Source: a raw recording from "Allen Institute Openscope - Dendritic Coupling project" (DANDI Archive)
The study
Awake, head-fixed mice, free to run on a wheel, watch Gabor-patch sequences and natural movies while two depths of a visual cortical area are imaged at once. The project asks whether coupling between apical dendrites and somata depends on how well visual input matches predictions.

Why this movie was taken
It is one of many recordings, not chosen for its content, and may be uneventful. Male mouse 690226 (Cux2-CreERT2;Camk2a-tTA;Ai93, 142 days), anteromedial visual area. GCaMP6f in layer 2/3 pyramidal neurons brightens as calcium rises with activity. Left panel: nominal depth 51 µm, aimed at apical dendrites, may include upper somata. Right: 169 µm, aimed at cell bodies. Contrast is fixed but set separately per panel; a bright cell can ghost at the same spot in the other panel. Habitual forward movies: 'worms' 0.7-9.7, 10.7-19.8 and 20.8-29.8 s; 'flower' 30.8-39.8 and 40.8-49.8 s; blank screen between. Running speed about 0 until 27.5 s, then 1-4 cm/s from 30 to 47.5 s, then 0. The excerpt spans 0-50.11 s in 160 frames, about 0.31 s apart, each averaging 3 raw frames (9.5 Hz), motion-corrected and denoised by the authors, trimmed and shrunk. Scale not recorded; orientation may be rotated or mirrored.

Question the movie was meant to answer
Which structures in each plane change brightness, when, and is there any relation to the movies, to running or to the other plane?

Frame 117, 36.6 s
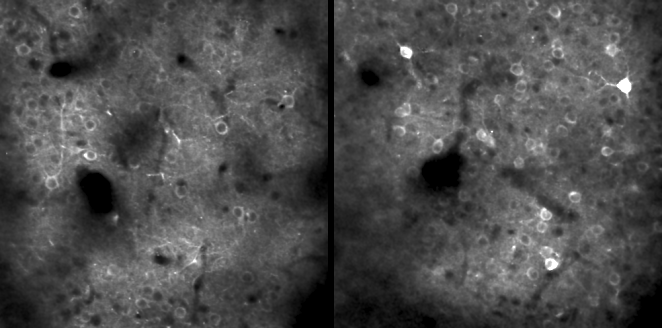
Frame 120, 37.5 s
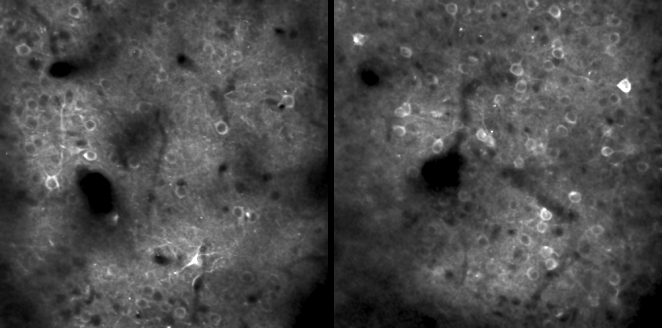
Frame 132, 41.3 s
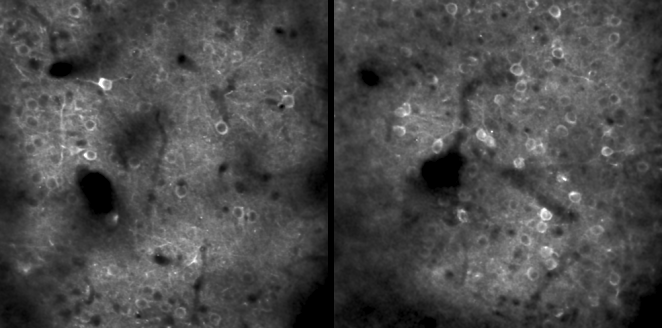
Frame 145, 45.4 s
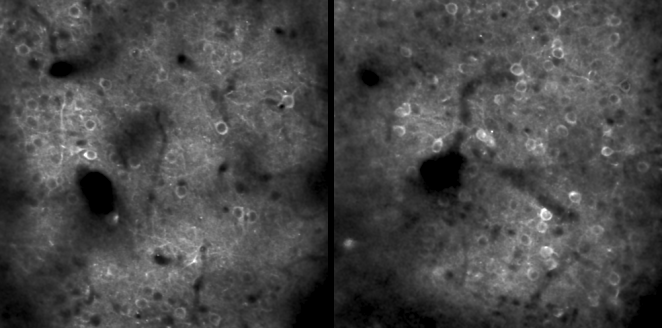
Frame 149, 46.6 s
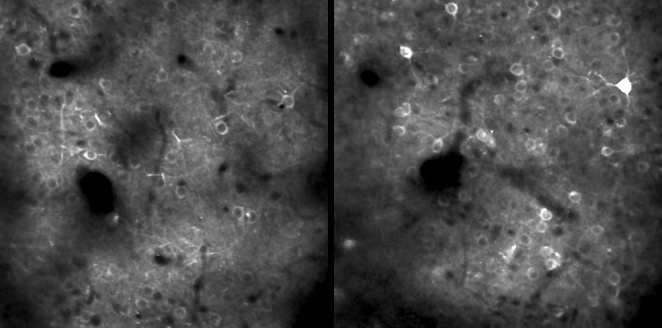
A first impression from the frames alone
A scattered group of deep neurons fires in the same order at nearly the same moment of both flower showings. In the frames, the edge neuron, the upper-vessel neuron and a lower cell brighten together at 36.2-36.6 s and again at 46.3-46.6 s (about 5.4 and 5.5 s into flower). A soma beyond the upper vessel follows at 37.2 and 47.0-47.3 s. The cells are far apart, so local signal spread is unlikely. Inference: successive movie moments, or a recurrent sequence started by the movie, drive an ordered ensemble. Limits: only two showings, the lower cell is weaker the second time, the last soma also fires at 32.5 s, and the mouse runs in both.

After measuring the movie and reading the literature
Same brain cells fire at one movie moment
In one mouse, seven widely scattered units (single cells or groups of co-active spots) in the deeper imaged layer lit up about five and a half seconds into both showings of one film clip, as expected of cells that respond to a particular moment in the film.

The causal tests come first because they could not be run: there are two flower showings, the mouse ran in both, and there are no clip pixels, eye traces, or scrambled or reversed clips. What follows shows a repeat at one clip time, not its cause.

Nerve cells in visual areas often respond to one brief moment of a film and again when it is replayed. In this one mouse, 7 of 105 deep units and 4 of 105 superficial units begin to brighten about 5.0-6.3 s into both flower showings. This exceeds a cell-shuffled control that searches all windows (p 0.001 and 0.004) and every time shift. The named edge, upper-vessel and lower cells reach half-rise at 5.3-5.7 s in both; the soma beyond the vessel follows at 6.2 and 6.0 s.

Processing is an unlikely source. No frame in either plane moves more than 0.1 pixel, neighbouring frames are never identical, and five of six superficial sites have no ghost below. Averaging three raw frames limits timing to 0.31 s and display clipping hides the edge cell's true peak. The first three cells are therefore not ordered reliably; only the later fourth is. The authors' denoising could alter fine time courses, but it would not easily create a pattern 10 s later. The 50 s excerpt limits the test to one pair of showings. The 'lower cell' is several structures, with different ones dominating each time.

Evidence against a strong reading: outside this window repetition is weak (p 0.06 and 0.085); worms does not repeat convincingly here; an unthresholded correlation was mixed or negative; one cell fires only in the first showing; and edge, upper-vessel and beyond-vessel cells also fire at other times.

Elsewhere, V1 of the same mouse repeats in all three flower pairs while still, and another still AM mouse repeats Touch of Evil in the deep plane. A third mouse repeats neither clip convincingly. No other recording has this particular peak, and the group did not co-fire under Gabors next day, with imperfect registration.

I infer separate stimulus-locked responses with variable gain. Running, arousal or gaze remains possible. An ordered internal ensemble is unsupported: members fire alone, membership changes and the last lag varies. AM-PM and V1 movie-fields at fixed clip times (PMC10619982), and sparse time-stable, gain-variable layer 2/3 episodes (PMC8397750), already describe this. Searches found no source paper. Nothing new in principle remains.

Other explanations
1. Recurrent ensemble or stored sequence launched by the clip (about 6%). For: several units together, last cell later both times. Against: members fire alone, membership and gain vary, and the lag of the last cell varies (about 0.9 v 0.6 s). Needed test (truncated, scrambled or reversed clips; many repeats) cannot be run here.
2. Running, arousal or eye movement coinciding in both flower showings (about 11%). For: running only around flower, worms (mostly still) do not repeat, eye position absent, speed given only per 2.5 s. Against: running covers 30-47.5 s but timing agrees within about 0.1 s (0.24 s for the last cell); clip-locking occurs without running in V1 of this mouse and in another AM mouse.
3. Artefact (about 2%). Against: all 160 frames in both planes shift <=0.1 px; no identical neighbouring frames; five of six superficial event sites have <=0.05 at the same deep spot, so are not ghosts, while (24,46) has 0.22 / 0.16 there and may be.
4. Chance (about 1%): see searched-window test, p 0.001 and 0.004; it rests on one pair of showings.

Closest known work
Nearest: PMC10619982 (opened in passages). Same: 97% of LGN, V1 and AM-PM units are movie-selective with movie-fields at fixed segments, in immobile or running mice; the code is stronger where frames change most. Differs: electrode recordings, another clip, many repeats. PMC8397750 (opened in passages). Same: layer 2/3 V1 calcium responses to repeated clips are sparse episodes precise in time with variable gain, shared across neurons. Differs: V1, GCaMP6s, 30 repeats a session over weeks. PMC8397766 (abstract only): V1 movie responses drift across sessions. PMC7018721 (abstract only): sparse reliable cells for static natural images. Left as new: only that this example is calcium imaging of two depths of AM in one mouse; no new principle.

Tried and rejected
Unthresholded trace correlation over all detected peaks did not support the claim in the superficial plane (population 0.198 v shifted 0.286) and was mixed in the deep plane (per-structure mean 0.095 v shifted 0.187; pooled 0.444 v 0.282). Its detection included many near-silent peaks, so I used onset events, which find the V1 positive case. My first window test was chosen after seeing the event and counted branches separately; one deep neuron alone gave 10 'shared structures'. It was replaced by merged units and a searched-window control. Merging uses trace similarity, so it can also join distinct co-active cells, for example (300,187) with (215,265). My earlier statements that Touch of Evil repeats in 15985198 and that only two recordings were testable are withdrawn. Strict four-cell order rejected as unresolved.

